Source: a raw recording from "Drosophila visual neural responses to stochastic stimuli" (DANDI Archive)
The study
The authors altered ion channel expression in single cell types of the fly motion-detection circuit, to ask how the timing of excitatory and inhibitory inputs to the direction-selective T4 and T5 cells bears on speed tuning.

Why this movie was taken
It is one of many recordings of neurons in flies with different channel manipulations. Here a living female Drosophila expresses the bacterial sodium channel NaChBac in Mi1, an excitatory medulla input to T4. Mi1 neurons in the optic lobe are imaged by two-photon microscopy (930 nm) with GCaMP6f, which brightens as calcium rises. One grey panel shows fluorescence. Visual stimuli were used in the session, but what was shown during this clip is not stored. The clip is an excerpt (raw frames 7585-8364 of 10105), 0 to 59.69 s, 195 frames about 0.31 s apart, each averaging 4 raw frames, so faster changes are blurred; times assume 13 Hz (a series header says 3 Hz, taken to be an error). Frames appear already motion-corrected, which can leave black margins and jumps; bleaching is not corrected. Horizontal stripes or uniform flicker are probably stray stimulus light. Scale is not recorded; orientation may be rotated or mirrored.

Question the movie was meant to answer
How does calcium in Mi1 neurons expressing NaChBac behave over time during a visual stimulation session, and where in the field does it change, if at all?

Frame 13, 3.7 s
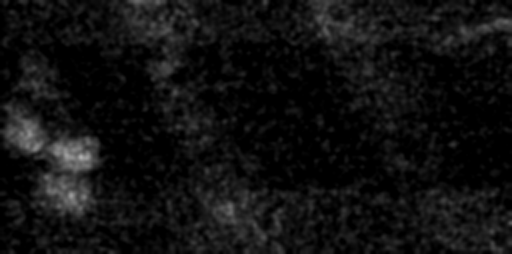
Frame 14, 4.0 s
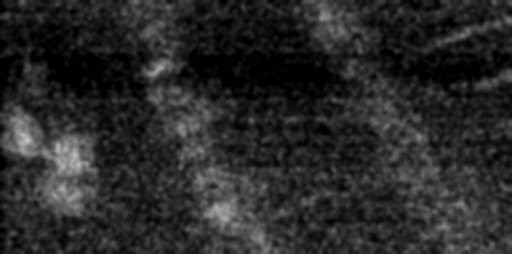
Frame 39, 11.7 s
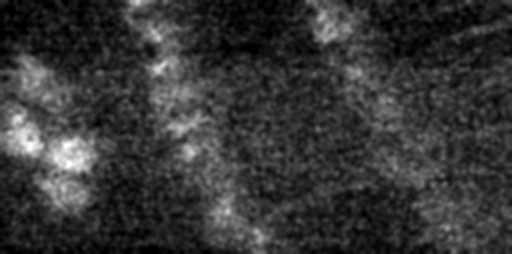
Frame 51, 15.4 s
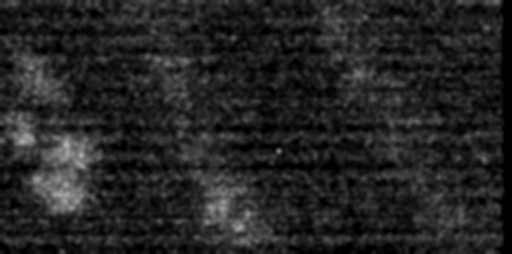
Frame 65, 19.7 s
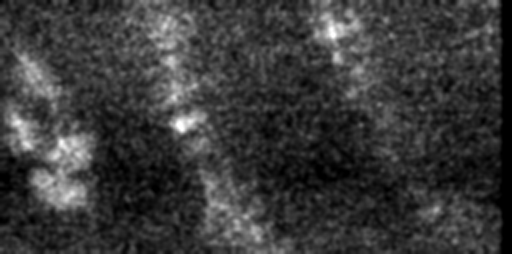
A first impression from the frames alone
Sharp-edged stray-light blocks may record fast luminance changes within the plain phase, and the fast Mi1 dips may follow them. The plain phase is not visually constant. In several frames the background is dark in one horizontal block and lighter in the rest, with abrupt edges (1.5, 4.0, 10.2, 20.9 and 22.2 s), and at 3.7 and 31.7 s most of the field is dark. Rows are scanned in sequence, so such edges probably mark the moment the screen changed. At 3.7, 22.2, 31.7 and 52.0 s a dark background coincides with weak arbors, and at 4.0, 23.7, 32.0 and 50.5 s a lighter one with stronger arbors. Mi1 is an ON cell, so some of the 0.3-1 s events the notes assign mostly to focus could be real responses to individual dark and light periods. The match is imperfect: arbors are strong against a fairly dark background at 30.2-30.5 and 59.7 s. Stray light also adds to the arbor pixels, though the arbor fall at 3.7 s exceeded the background loss.

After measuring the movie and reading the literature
Stray screen light predicts fly neuron brightness
In this recording, light leaking from the fly's display flickers irregularly in alternate five-second periods, and the Mi1 nerve-cell branches tend to be brighter during and just after brighter leak light and dimmer during and just after darker leak light, so part of their rapid fluctuation looks like an ordinary visual response, while much of it remains unexplained.

What could not be tested comes first: the unaveraged recording, a wild-type control and a focus (z) record were not available, and the source paper could not be opened. One movie shows no relation and another loses it after movement covariates.

Mi1 cells are ON neurons, so their calcium should rise shortly after light and fall shortly after dark. The first reader saw sharp horizontal background blocks between striped phases and proposed that they record the screen and that some fast arbor dips follow it.

The blocks are there. Background in tissue-free pixels alternates about every 5 s between a steady, finely striped state and an irregular one with three times the frame-to-frame SD (30.8 against 10.1). Edges span two or three scanned rows and run across the field. Four of five other movies alternate likewise, one faintly. The dataset title names stochastic stimuli, so irregular luminance is the simplest reading, but that is inference.

Do arbors follow? Simple correlation misleads, because striped frames also correlate at lag zero (0.57). With that spill-over removed, partial correlations in the main movie are 0.47 with current luminance, 0.35 with luminance one frame before and 0.06 one frame after. No circular shift of 85 matched the first two. The current-frame coefficient is positive in 6 of 6 epochs, the preceding one in 5 of 6 and the following one in 2 of 6. Of the 12 darkest frames, 10 have weak arbors. Adding leak to striped-phase signals does not create the lag. Maps of the preceding-frame effect draw out cell bodies and arbors.

The claim must stay narrow. After movement covariates it holds in 3 of 5 movies, which come from only two flies, both NaChBac; it is lost in the slo fly and absent in a dim third NaChBac fly. In the main movie luminance explains about a quarter of plain-phase arbor variance out of sample, and past frames alone 1%. Arbor SD in steady striped frames is 39 against 49, so movement, focus or spontaneous change remains important. Of the named events, 3.7 and 31.7 s fit well, 52.0 s weakly; 4.0 s is not bright, and 30.2 and 52.3 s go against it. A first focus covariate made the lag non-significant (p 0.18), and I changed it afterwards.

Mi1 ON responses to full-field flashes and noise are published, and projector bleed-through is a recognised nuisance. So the blocks are confirmed, the link to Mi1 is partly supported, and the biology is ordinary. What remains is practical: leak light may time the stimulus in these files.

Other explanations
1. Additive stray light only (about 5% as full account). For: strong same-frame relation. Against: same-row subtraction; held-out dark pixels flat in the main movie; simulation of same-frame leak gives no t-1 term. Caution: held-out pixels were not flat everywhere (rec_15982195 0.39 at t, 0.17 at t-1; rec_15982333 -0.47 at t), so background subtraction is imperfect there.
2. Arbor haze in the background pixels (about 5% as full account, a real part of lag 0). For: striped frames still give r 0.49, slope 0.116. Against: survives decontamination; sharp row edges; no t+1 effect.
3. Focus or tissue movement (about 10% as full account; very likely much of the remaining variance). For: arbor SD is 39 in striped frames, with steady screen, against 49 in plain; x-shift follows phase; 30.2 and 52.3 s contradict luminance; in the slo movie shift and pattern alone reach R2 0.72 and abolish the lag. Against in the main movie: covariates leave t-1 at 0.33; before/after asymmetry. No z measurement exists.
4. NaChBac-specific effect: untestable here without wild-type flies.

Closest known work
Nearest opened: PMC13211874 (passages). GCaMP6f in Mi1: full-field flashes give a transient ON rise, plateau and return to baseline; ternary noise bars give a fast ON, slow OFF filter, citing Arenz 2017. Same: sign and short lag. Differs: known stimulus, no channel manipulation, stimulus not read from leak. 
PMC7515906 (opened in passages): projector bleed-through into detectors in fly two-photon imaging and filters against it. Same: leak. Differs: blocks it. 
PMC8371135 (opened in passages): ternary noise for Tm9, indirect. 
PMC7864920, PMC9041195: not opened (openings only). PMC4243710, PMC5606228: not in the open collection.
Left as new: only the practical use of leak light to time the stimulus in these archived files; no new biology.

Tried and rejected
Correlation without decontamination: rejected at lag 0, striped frames give similar r (0.57 against 0.60). Pattern similarity to the mean as focus covariate: main t-1 fell to 0.12, epoch-shuffle p 0.18; replaced by gain-normalised pattern PCs plus shift because similarity follows signal strength, a choice made after seeing that result. Frozen noise across epochs: pair correlations -0.36 to 0.44, no exact repeat, coarse alignment. Negative t-2 weight: not claimed, striped frames show it more strongly. Striped lag-1 correlation is also positive in rec_15983235 (0.35) and rec_15982869 (0.23) before decontamination.
Could processing make the result? Frames are non-overlapping four-frame means (record), so averaging cannot copy luminance of t into t-1, but it blurs block lengths: a block edge is real, its extent is not a single stimulus duration. Motion correction can shift rows but a one-sided lag from it is unlikely (inference). Black-level clipping affects about 2% of background pixels in plain frames. The excerpt covers 780 of 10105 raw frames.

